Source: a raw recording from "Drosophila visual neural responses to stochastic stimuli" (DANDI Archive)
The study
The authors image neurons of the motion-detection circuit in the optic lobe of living fruit flies during visual stimulation. They alter ion channel expression in single cell types to ask how the timing of excitatory and inhibitory inputs relates to the speed tuning of the direction-selective T4 and T5 cells. Mi1 is a medulla neuron that excites T4 (light edges).

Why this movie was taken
It is one of many recordings, here from a female control fly with no manipulation listed (Mi1_GC6f); others in the set have RNAi in Mi1. Mi1 neurons express the calcium indicator GCaMP6f (brighter when calcium rises), imaged by two-photon microscopy (930 nm). One greyscale fluorescence panel. This 59.69 s excerpt (195 frames, about 0.31 s apart) averages four raw frames per movie frame, so faster changes are blurred. Timing assumes 13 Hz; the series header says 3 Hz, taken to be an error. Contrast is fixed, with light smoothing and 2x enlargement. Stored frames appear already motion-corrected, so black margins or jumps can occur; bleaching is not corrected. Scale and the stimulus during the clip are not recorded; stripes or uniform flicker are probably stray stimulus light. No label identifies individual structures. The clip was not chosen for its content and may be uneventful.

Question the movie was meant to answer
Does calcium fluorescence in control Mi1 neurons change during the session, and if so where and with what time course?

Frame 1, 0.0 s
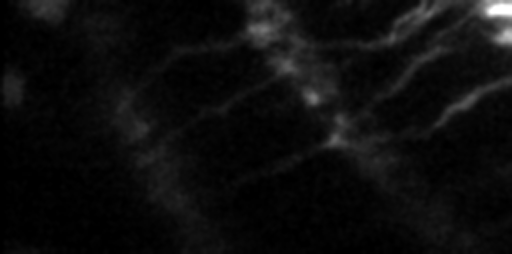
Mi1 neurons carry light-increment signals through the medulla, roughly one cell per visual column. From other work, Mi1 has its cell body in the outer medulla cortex. Its neurite runs inward, arborising in layers M1 and M5 and ending in M9/M10. Light hyperpolarises L1, whose glutamate inhibits Mi1. Brightening therefore relieves that inhibition, and GABA receptors in the circuit also contribute (PMC6845231), so Mi1 depolarises, calcium enters, and the terminals release acetylcholine onto T4 dendrites in M10. How fast Mi1 rises and decays helps set T4's speed tuning, so this unmanipulated cell type provides the reference for the ion-channel knockdowns.

Here several winding neurites enter a beaded band of arbors, and thinner processes continue from it to a second, fainter band, as expected of columnar neurons crossing successive layers. The very bright bodies on the side from which the neurites come are probably Mi1 somata. That would make the first band an outer layer, perhaps M1, and the second a deeper one, though nothing labels them.

GCaMP6f signal is modest in the arbors, strongest in a few varicosities. One frame cannot separate resting calcium from indicator expression or the amount of membrane in focus, so activity must be judged by change within the same arbor.

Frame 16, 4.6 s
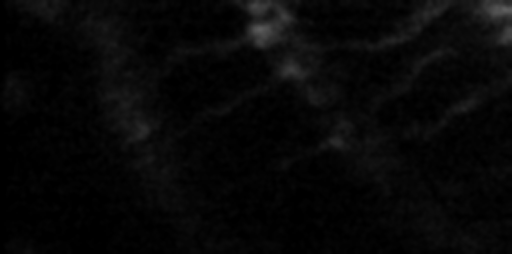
The Mi1 population loses fluorescence over this interval, but the pattern looks more like brain movement than a clean calcium decay. Arbors, neurites and connecting processes first sharpen and brighten, by up to about half, until 1.5 s. From 2.8 s the probable somata and a compact outer-band varicosity then drop within about 0.6 s, and by 4.6 s they and most incoming neurites have fallen to near a quarter of their 1.5 s level.

The blurred bodies beyond the deeper band dim with them. A synaptic response should appear mainly in the arbors, and from other work insect somata usually show weaker, slower calcium signals. The neurites also blur and resharpen, and faint ones come and go, so the tissue is probably shifting through the focal plane.

The fade is sorted by column. Between 2.5 and 4.6 s one Mi1 column loses less than a fifth of its signal in outer arbor, connecting process and deeper arbor alike, while two neighbouring columns lose roughly half. That could be a tilt of the tissue or a local calcium difference. Darkening, which would renew L1's glutamatergic inhibition of Mi1, could also lower calcium, but this stretch cannot show that it did.

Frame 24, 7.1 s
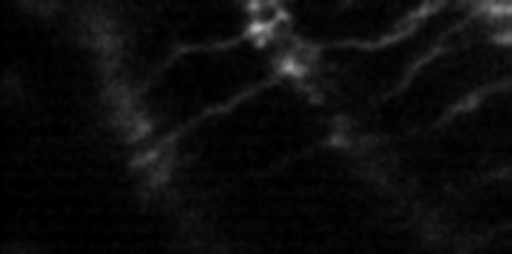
The Mi1 neurons regain only part of their signal, first together and then mainly in one column. Within about 0.3 s, by 4.9 s, outer arbors, connecting processes and deeper arbors brighten by 30 to 95% and sharpen. The incoming neurites gain too, but the probable somata return to only about two fifths of their 1.5 s level, and the compact outer-band varicosity stays faint. Calcium entry can raise GCaMP6f this fast, but it would not by itself restore fine outlines. The tissue has probably come back towards focus without returning to its first position.

After that, the columns diverge. In one Mi1 column the outer arbor, its process and the deeper arbor near the end of that process each brighten by 80 to 90% from about 5.5 to 7.1 s, while those of its neighbours gain 20 to 40%. Depolarisation confined to one column could do this, since each Mi1 samples mainly one point in visual space. However, the connecting process also becomes more continuous, and other neurites dim and return on their own schedules, so a small tilt remains at least as likely.

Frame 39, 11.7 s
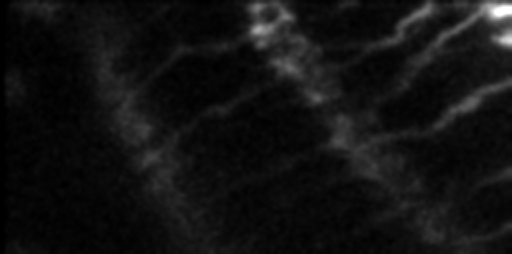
The Mi1 population switches abruptly back to a bright-soma state. Between 7.1 and 8.3 s the probable somata more than double and the compact outer-band varicosity doubles, so the dim stretch that began near 3 s lasted about 5 s. The blurred bodies beyond the deeper band follow by 9.2 s. The column that stood out at 7.1 s has meanwhile lost a third of its signal by 8.0 s in outer arbor, connecting process and deeper arbor. GCaMP6f can decay this fast once calcium entry stops, so a brief depolarisation of one column remains possible.

Yet the strands joining the somata change as they brighten, and new parts of the outer band come into view, which fits a shift to a different slice of tissue better. Around 9.2 s several neurites change shape, one becoming thin and sharp, and by 10.2 s the earlier outlines are largely back. Such a reversible change of form is movement, not calcium.

From 10.2 to 11.7 s the deeper arbors gain 35 to 50% and the outer arbors up to 30%, while the upper probable soma barely changes. A small calcium rise in the synaptic layers could contribute, but the cell-free background rises as well.

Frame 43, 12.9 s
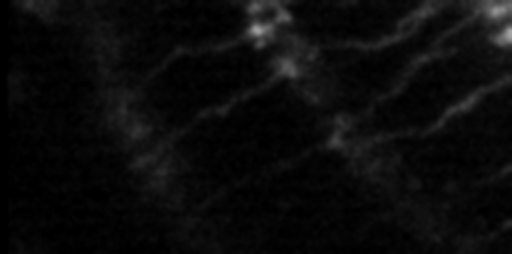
The Mi1 population falls back towards the dim-soma state first seen near 3 s, about 9.5 s after that first fall. From 12.0 to 12.9 s the probable somata lose about half and a quarter of their signal, the compact outer-band varicosity half, and the incoming neurites about 40%. Deeper arbors lose a third to a half, while a few compact outer-band arbors keep about 80%. Neurites narrow into sharper threads by 12.6 s and then dim. The probable somata change shape too, which synaptic inhibition of the arbors would not explain.

In one Mi1 column the outer arbor condenses and its connecting process holds its signal and becomes more continuous, yet the deeper arbor at its end fades by a third. Depolarisation should raise calcium in the output terminals as well, so the process has probably just come to lie more fully within the focal plane.

By 12.9 s one apparent neurite resolves into two strands near the somata, as in the earlier dim stretch. These are probably fibres of neighbouring Mi1 cells running close together, though a branch is possible.

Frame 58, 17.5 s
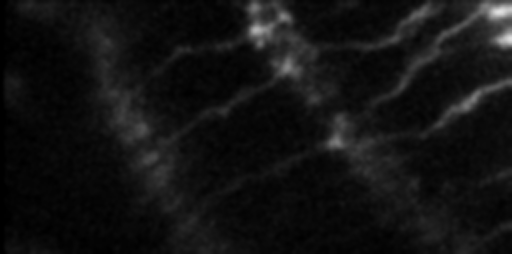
The Mi1 population stays dim on the soma side for about 4.5 s and then recovers in one broad step. Within this stretch neurites sharpen at 14.5 s and weaken to a low near 16.0 s, while the deeper arbors of one column rise and fall separately. By 17.5 s probable somata, incoming neurites and both arbor bands all brighten, about 9.5 s after the previous return at 8 s.

A light increment over many columns could raise calcium in all these Mi1 cells, and from 16.0 s the deeper arbors, where T4 would be contacted, gain by 65 to 140%. That matches the probable somata, which rise two- to threefold, so this step is not confined to the synaptic layers. The brightest outer-band arbors gain only about 40%, and the cell-free background also rises clearly at 17.5 s, so added stray or out-of-focus light is likely. Refocusing explains much of the change, although a calcium rise could be hidden within it.

The paired strands near the somata alternate: the neurite runs mainly into one at 16.6 s and continuously into the other at 17.5 s. This probably reflects different depths of a fork or of closely apposed fibres, leaving branching unresolved.

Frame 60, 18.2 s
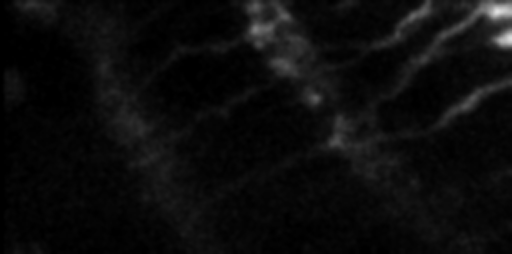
The Mi1 population quickly loses much of the signal it had gained by 17.5 s, but only in the arbors, processes and some neurites. Deeper arbors, connecting processes and most outer-band arbors lose 30 to 50% by 18.2 s, mostly after 17.8 s. The probable somata end where they were at 17.5 s, after a brief peak, which is closer to what falling calcium in the synaptic layers would look like. GCaMP6f can decay this fast, so a small end-of-response component is possible, although the cell-free background falls by a third as well.

The outlines also change. A compact outer-band varicosity, bright in the first seconds and again from 8 to 12 s, returns by 17.8 s and persists as its neighbours fade. A faint strand appears beside one incoming neurite and becomes more continuous, while that neurite's original path into the arbors weakens. Different Mi1 membrane is therefore probably entering the plane. Since the varicosity comes and goes with the somata, it is weak evidence for local calcium entry. Whether the strand is a branch or a neighbouring cell's fibre remains unclear.

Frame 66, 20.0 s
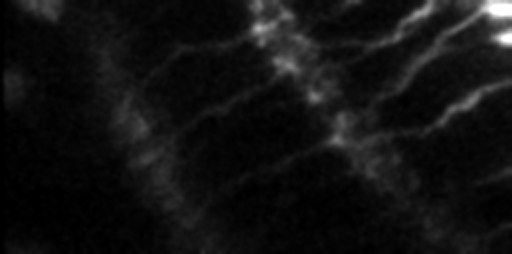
The Mi1 population rises slightly, falls, then brightens broadly again, with a common cause more likely than separate column responses. Outer and deeper arbors gain modestly by 18.8 s, fade by about a third to a low at 19.4 s, then recover 1.5- to 2.4-fold by 20.0 s along with connecting processes, neurites and probable somata.

The compact varicosity noted at 18.2 s dims and recovers with neighbouring arbors, so nothing here suggests independent calcium entry. Its longer absences and returns still follow the probable somata, which suggests that it lies at a different depth from the steadier arbors.

At 19.4 s the probable somata lose only about a fifth while arbors lose a third, and the final recovery largely restores the same arbor shapes. A shared calcium rise, as L1's inhibition weakens across columns, is therefore somewhat more plausible here than before. But the somata also gain by a third to a half at 20.0 s, and one column's connecting process goes from almost invisible to continuous within about 0.6 s. Refocusing remains the likelier main cause; without a stimulus record, the two cannot be separated.

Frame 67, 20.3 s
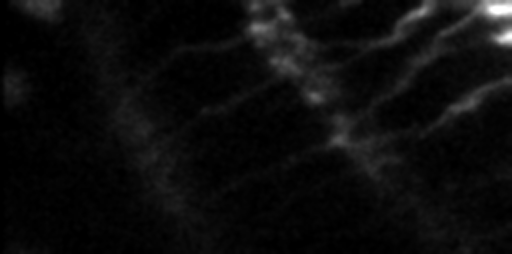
The Mi1 population loses the gain it had just made at 20.0 s within a single frame, so that brightening was brief and does not look like a sustained calcium response. Outer arbors, deeper arbors, connecting processes and incoming neurites all dim together by 20.3 s. GCaMP6f can fall appreciably in 0.3 s once calcium entry stops, so the end of a short, shared depolarisation is possible.

However, the outer arbors also soften, the lower probable soma changes shape, and one incoming neurite loses its clear link to its arbor. Meanwhile faint strands from two other neurites stay traceable into the outer band despite the general dimming. Falling calcium would dim these fibres without redistributing their visible paths, so a small tissue shift probably explains most of the loss. The compact varicosity dims less than its neighbours, but this single step does not show separate calcium regulation there. The shared calcium rise suggested at 20.0 s is therefore weakened, though not excluded.

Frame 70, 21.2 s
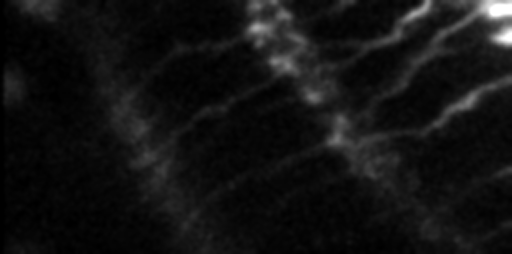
The Mi1 population recovers over about 0.9 s, and the return of fine structure again points mainly to tissue settling back into the focal plane. At 20.6 s the change is uneven: the deeper arbors gain first, by a quarter to nearly a half, while the outer arbors stay level and one incoming neurite regains its link to its outer arbor. By 20.9 s both bands, their connecting processes and the lower probable soma brighten. At 21.2 s the outer arbors resolve into finer branches and varicosities, and fainter neurites of neighbouring columns are clearer.

A rise that starts in the deeper arbors would increase acetylcholine release onto T4 if it were calcium, so a shared calcium rise could contribute. But the cell-free background also lifts at 20.6 s, the compact varicosity changes little afterwards, and a calcium rise would not by itself sharpen membranes or restore a neurite's path before its arbor brightens. The repeated, irregular losses and recoveries since 18.2 s probably reflect small brain movements, perhaps from muscle contractions, rather than Mi1 responses.

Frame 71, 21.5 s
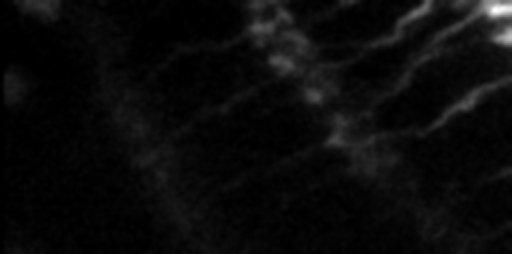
The Mi1 population loses most of its 21.2 s gain within one frame, in a dip much like the one at 20.3 s. The loss is graded along the cells: deeper arbors lose about half, outer arbors and connecting processes 40 to 48%, incoming neurites just over a third, and the upper probable soma a quarter. Arbors falling more than somata is what a brief calcium decay in the synaptic layers would look like, and GCaMP6f can fall appreciably in 0.3 s, so the end of a short shared depolarisation remains possible.

The blurred bodies beyond the deeper band lose about a quarter too, though, the cell-free background also falls, and the outer arbors lose their fine branches. One incoming neurite becomes a smoother, more continuous strand near the outer band even as its surroundings darken. Falling calcium would not improve a fibre's continuity, so another small shift in depth or tilt is the likelier main cause. The compact varicosity dims with its neighbours this time, giving no sign of separate calcium control there.

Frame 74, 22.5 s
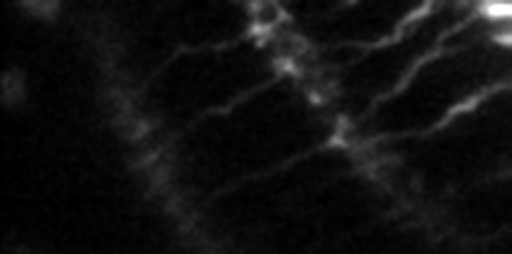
The Mi1 population brightens over the next second, in a sequence that suggests a small shared calcium rise at most, with a change of focal plane on top. By 22.2 s the deeper arbors gain 60 to 70%, outer arbors and incoming neurites 30 to 50%, and the probable somata about a quarter. The deeper arbors then nearly level off, while two columns' outer arbors step up again by 22.5 s. The gain is therefore strongest in the output layer, as weaker inhibition from L1 could produce, but it is not confined there.

The last step looks more mechanical. By 22.5 s the connecting processes of three columns become clearly continuous, and their outer arbors condense into compact varicosities. Yet the diffuse arbor beside the compact varicosity fades while the varicosity itself holds, and one of two strands converging on an incoming neurite nearly disappears while the other stays clear. The lower probable soma also flattens and dims as the upper one holds. A calcium rise would not swap visible membrane this way, so the tissue has probably shifted again, bringing these columns' axes into the plane.

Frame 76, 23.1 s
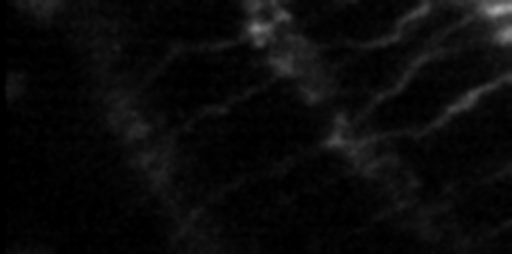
The Mi1 population loses its 22.5 s gain in two steps and enters the dim-soma state for the third time, about 10 s after the fall near 12.6 s. Brain movement clearly dominates. By 22.8 s the compact varicosity loses about a third, more than neighbouring outer arbors and connecting processes, while the lower probable soma loses a quarter. One incoming neurite already becomes more continuous toward the outer band, and the clearer of the two converging strands near the somata gives way to the other. A small calcium decay, as from renewed L1 inhibition, could contribute but would not do this.

By 23.1 s the upper probable soma falls to little over half and changes shape, and both arbor bands and their connecting processes fade. A wider dark margin at the edge beyond the deeper band suggests that motion correction compensated for a sideways displacement, probably with some change in depth. Meanwhile one neurite is traceable right up to its outer arbor, and faint fibres of columns farther along the band lengthen. Falling calcium would not reveal these. The compact varicosity fades with the somata, again giving no sign of independent calcium entry.

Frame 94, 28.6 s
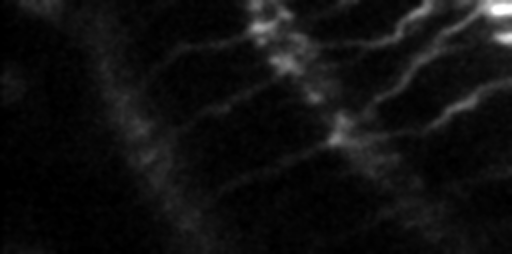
The Mi1 population holds the dim-soma state for about 4 s and then returns, as it did near 8 and 17.5 s. From 24.0 to 26.8 s the probable somata and most incoming neurites stay near 40 to 50% of their 22 s level, while the columns' inner axes lie in view: connecting processes are continuous and deeper arbors steady, apart from a dip at 24.9 s, when one column's process nearly disappears. By 27.7 s the deeper arbors and two connecting processes weaken by a fifth to a third as some incoming neurites sharpen. At 28.6 s the probable somata, neurites and outer arbors brighten strongly.

These returns come about 10 s apart, so a periodic cause is likely. The last gain spans many columns, so a shared calcium rise, as L1's inhibition weakens, could contribute. However, the deeper arbors, where T4 would be contacted, gain 30 to 50%, while the probable somata gain 70 to 90%.

The compact varicosity almost vanishes between 24.0 and 26.8 s while arbors on either side stay visible, then returns with its surrounding fine branches. It is probably at a slightly different depth.

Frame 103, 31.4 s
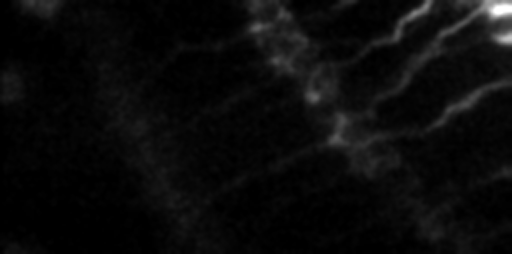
The Mi1 population loses signal mainly in two columns, and a changing optical section again explains most of it. Between 30.2 and 31.4 s these columns each lose about half of their signal in outer arbor, connecting process and deeper arbor together. A third column's outer arbor and process lose only about a fifth, and the probable somata about a tenth. Local L1 inhibition could lower calcium throughout two Mi1 cells while sparing others, so some calcium fall is possible. But incoming neurites narrow and sharpen, the blurred bodies beyond the deeper band become clearer from 29.5 s, and the lower probable soma ends up crescent-shaped.

One neurite shows the shift best. At first it runs straight to an outer arbor; by 30.2 to 30.5 s a second strand also leaves it, and by 31.4 s that strand dominates, leading toward the arbor around the compact varicosity. This varicosity stays bright as a looped arbor resolves beside it. It therefore probably belongs to its own Mi1 column. Closely apposed fibres of neighbouring Mi1 cells seem likelier than a branch.

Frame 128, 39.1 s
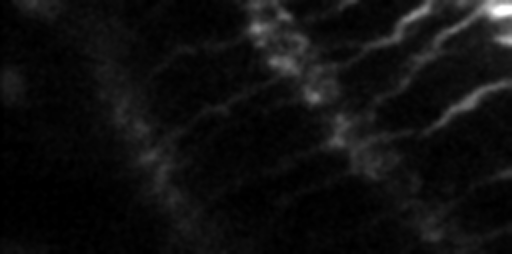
The Mi1 population goes through another dim-soma stretch and return, closely resembling those before it and again about 10 s after the last, which favours a recurring brain movement over separate visual responses. Near 32.9 s the probable somata and incoming neurites drop, and by 33.8 to 35.1 s one column's outer arbor, connecting process and deeper arbor become clear together. The compact varicosity nearly vanishes until about 37 s, then returns with its looped arbor as neurites and somata brighten sharply near 38 s. The two strands converging near the somata also trade prominence and trade back.

The deeper signal also spreads between columns: the first column's terminal peaks near 35.7 s, while a neighbour's connecting process and terminal roughly double by 36.3 s, before the somata return. Sequential light on neighbouring columns could do this, but a tilting section is likelier.

Compared with 31.4 s, the two columns that had faded are 1.6 to 2 times brighter at 39.1 s in outer arbor, process and terminal alike, while the somata match. Calcium entry throughout those cells is possible, although the lower soma's changed shape shows that the section is not identical.

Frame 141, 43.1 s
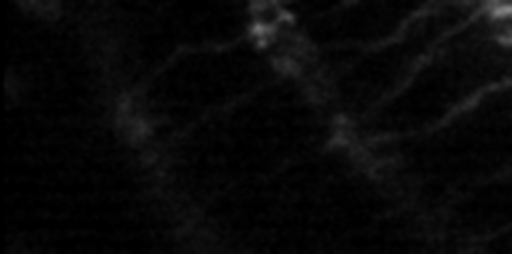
The Mi1 population ends this interval in a fast, widespread loss of signal that looks like another swing of the tissue out of the focal plane, about 10 s after the fall near 32.9 s. Until 42.5 s the probable somata stay bright. At 41.2 s one column's neurite, outer arbor and connecting process briefly line up into a continuous path, then separate again. By 41.8 s the arbors of both bands weaken by a fifth to a third and then partly recover by 42.5 s, so a small calcium dip there is possible.

By 43.1 s the somata and incoming neurites fall to about 40% within 0.6 s, and the compact varicosity vanishes. Yet one Mi1 column resists, keeping 80 to 90% in outer arbor, connecting process and terminal while its neighbours keep about half. Local light could depolarise that column while L1 inhibits its neighbours, but this would not explain such a steep loss from somata and neurites. The same column resisted the fade at 4.6 s and stood clear from 33.8 to 35.1 s, so the brain probably returns repeatedly to the same tilted position.

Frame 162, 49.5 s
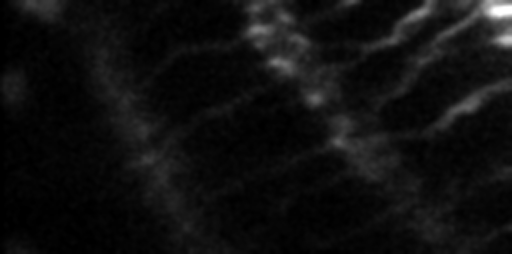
The Mi1 population repeats the dim-soma stretch and return, so the tissue is probably swinging again through much the same positions. The column that resisted the fade at 43.1 s keeps its bright outer arbor, continuous connecting process and defined terminal until about 47.4 s, while the probable somata stay dim. Between 46.2 and 47.4 s neighbouring columns' connecting processes and one terminal strengthen by about half or more, as they did near 36 s. By 48.6 s all these processes fade, the probable somata and incoming neurites roughly double, and the compact varicosity returns.

The strands converging near the somata also exchange prominence, which calcium would not cause. Returns near 8, 17.5, 28, 38 and 48 s are regularly about 10 s apart, each after roughly 5 s dim. Such regularity makes an external or stimulus-linked cause more likely than occasional movement. A repeating stimulus could drive calcium at that interval too. From 48.6 to 49.5 s both arbor bands gain 20 to 50%, so a small shared calcium rise may contribute, but connecting processes also reappear, again suggesting refocusing.

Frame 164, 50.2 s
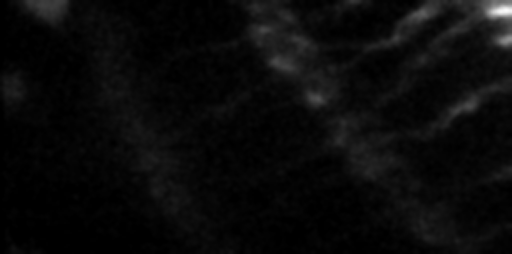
The Mi1 population loses the gain of 49.5 s within about 0.6 s, and a change of optical section again explains most of it. Both arbor bands dim in two steps by a third to a half, the deeper one to a diffuse haze by 50.2 s. The upper probable soma loses only a fifth, and renewed L1 inhibition could produce such a difference; GCaMP6f can decay this fast, so a small calcium fall is possible. But the incoming neurites and the lower soma lose over a third, so the loss is not confined to synaptic layers.

One column's connecting process becomes sharper and more continuous at 49.8 s while its neighbours fade, and is largely lost at 50.2 s. One incoming neurite blurs while another stays a fine thread, and the blurred bodies beyond the deeper band hold nearly all their brightness as the Mi1 arbors darken. The compact varicosity outlasts the neighbouring column's, which has almost gone by 50.2 s.

This combination resembles 31.4 s rather than the excursions in which the compact varicosity vanished, so the tissue has probably tilted the other way.

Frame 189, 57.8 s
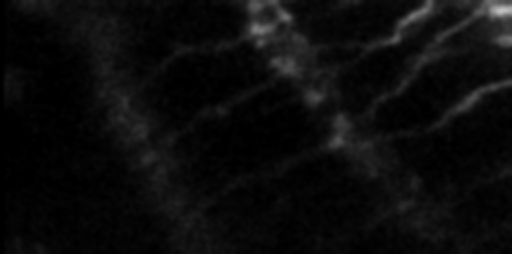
The Mi1 population passes through another very similar dim-soma stretch, the sixth in the clip counting those that began near 3, 12.6, 23, 33 and 43 s. At 51.4 s the probable somata, neurites and outer arbors brighten and sharpen, undoing the fade at 50.2 s. Near 52.9 s the somata fall, and by 54.2 s they keep about a third, most neurites dim and the compact varicosity vanishes, while two columns' connecting processes become continuous and their terminals resolve. A third column's process and terminal follow by 55.4 s. By 57.8 s the somata, neurites and varicosity are partly back and the terminals are diffuse.

The somata thus alternate between about 5 s bright and 5 s dim, on the assumed clock, which is more regular than chance brain movement. From other work on this circuit, 5 s full-field ON and OFF flashes are used, and Mi1 calcium peaks at ON and settles within 2 s (PMC6845231). Here the somata hold a flat plateau, and two strands near them exchange again, so a movement locked to the stimulus is likelier than that response alone.

Calcium changes may be hidden within these swings, so this recording gives no clean time course for Mi1 calcium.

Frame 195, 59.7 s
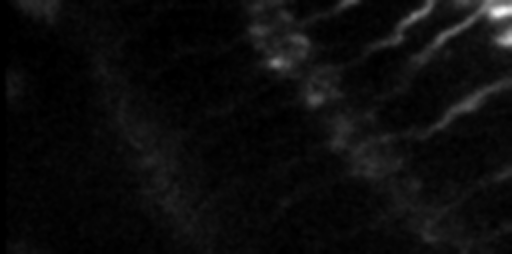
The Mi1 population ends the excerpt with a loss concentrated in particular columns and compartments. All Mi1 compartments dim together by a quarter to a half at 58.2 s and recover by 58.8 s, too briefly to separate movement from a shared calcium dip. By 59.7 s one column then loses about half its signal in outer arbor, connecting process and deeper arbor alike, and a second column's process nearly halves. The third column's terminal is unchanged, and the probable somata gain 10 to 25%.

Locally renewed L1 inhibition could lower calcium throughout one Mi1 cell, but it would not change which fibres are visible. Near the somata, two strands separate at 59.1 s, and one then replaces the other. A looped outer arbor resolves, and a neurite farther along the band becomes traceable to its arbor. This resembles 31.4 s, again following a return from the dim-soma state, so the swing probably repeats in both directions.

Across the excerpt, no Mi1 calcium response can be isolated. That does not show these control neurons were silent.

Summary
Mi1 neurons carry light-increment signals from the outer medulla to T4. From other work, brightening relieves L1's glutamatergic inhibition, with GABA receptors also contributing (PMC6845231), so Mi1 depolarises, calcium enters, and its deep terminals release acetylcholine. Here the Mi1 neurites run from probable somata into an outer arbor band, and thinner processes continue to a deeper band where T4 would probably be contacted.

GCaMP6f signal alternated between two states about every 10 s. Probable somata, some neurites, a compact outer varicosity and bodies beyond the deeper band were bright for about 5 s, then dim for about 5 s. They fell near 3, 12.6, 23, 33, 43 and 53 s and returned near 8, 17.5, 28, 38, 48 and 57.8 s. Soma signal changed two- to threefold, while one column's outer arbor and terminal hardly followed. Faster ups and downs lay on top, with sharp dips at 20.3, 21.5 and 58.2 s. Different strands and arbor parts were visible in the two states, so tissue movement probably explains much of the cycle. Calcium changes may lie within it.

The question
The movie answers this only partly. Mi1 fluorescence clearly changes, in somata, neurites, connecting processes and both arbor bands, within one frame or in a regular cycle of about 10 s. Whether calcium changes cannot be decided, because different membrane comes into focus as brightness changes. The best calcium candidates are brief: arbor falls at 18.2, 19.4, 20.3 and 21.5 s that exceed those of the somata, and the 21.8 to 22.2 s gain, strongest in deeper arbors. None is free of movement, cell-free background often changes too, and the stimulus is unknown, so no Mi1 time course can be given. There is no bleaching trend: the steadiest column returns to within about 10% in every dim-soma stretch.

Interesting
1. The 10 s cycle is probably timed from outside. Another control fly (rec_15982943) shows the same 10.0 s period, but there both arbor bands brighten about twofold with little change of form, as calcium would. In related work, 5 s full-field ON and OFF flashes drive Mi1 (PMC6845231). In this fly the flat soma plateau and exchanged strands suggest movement locked to the same cycle, perhaps with calcium beneath. I am sure of the recurrence, fairly sure of external timing, unsure of the mix. Imaging volumes with a calcium-insensitive red marker, while filming the fly and logging the stimulus, would test it.

2. On a scale of a second or less, each column's outer arbor, connecting process and terminal rise and fall together (correlation about 0.9, against 0.6 between columns). Mi1 depolarisation spreading through one cell would do this, but so would each column lying at its own depth in moving tissue. My confidence in a calcium cause is low. Ratiometric volume imaging during local light flashes would test it.

3. Two strands near the somata exchange prominence with the cycle, and another neurite appears linked to different outer arbors at different times (28.6 to 31.4 s). Fibres of neighbouring Mi1 cells probably run closely together, though branching is possible. My confidence is moderate. Sparse multicolour labelling or connectome tracing would show which.

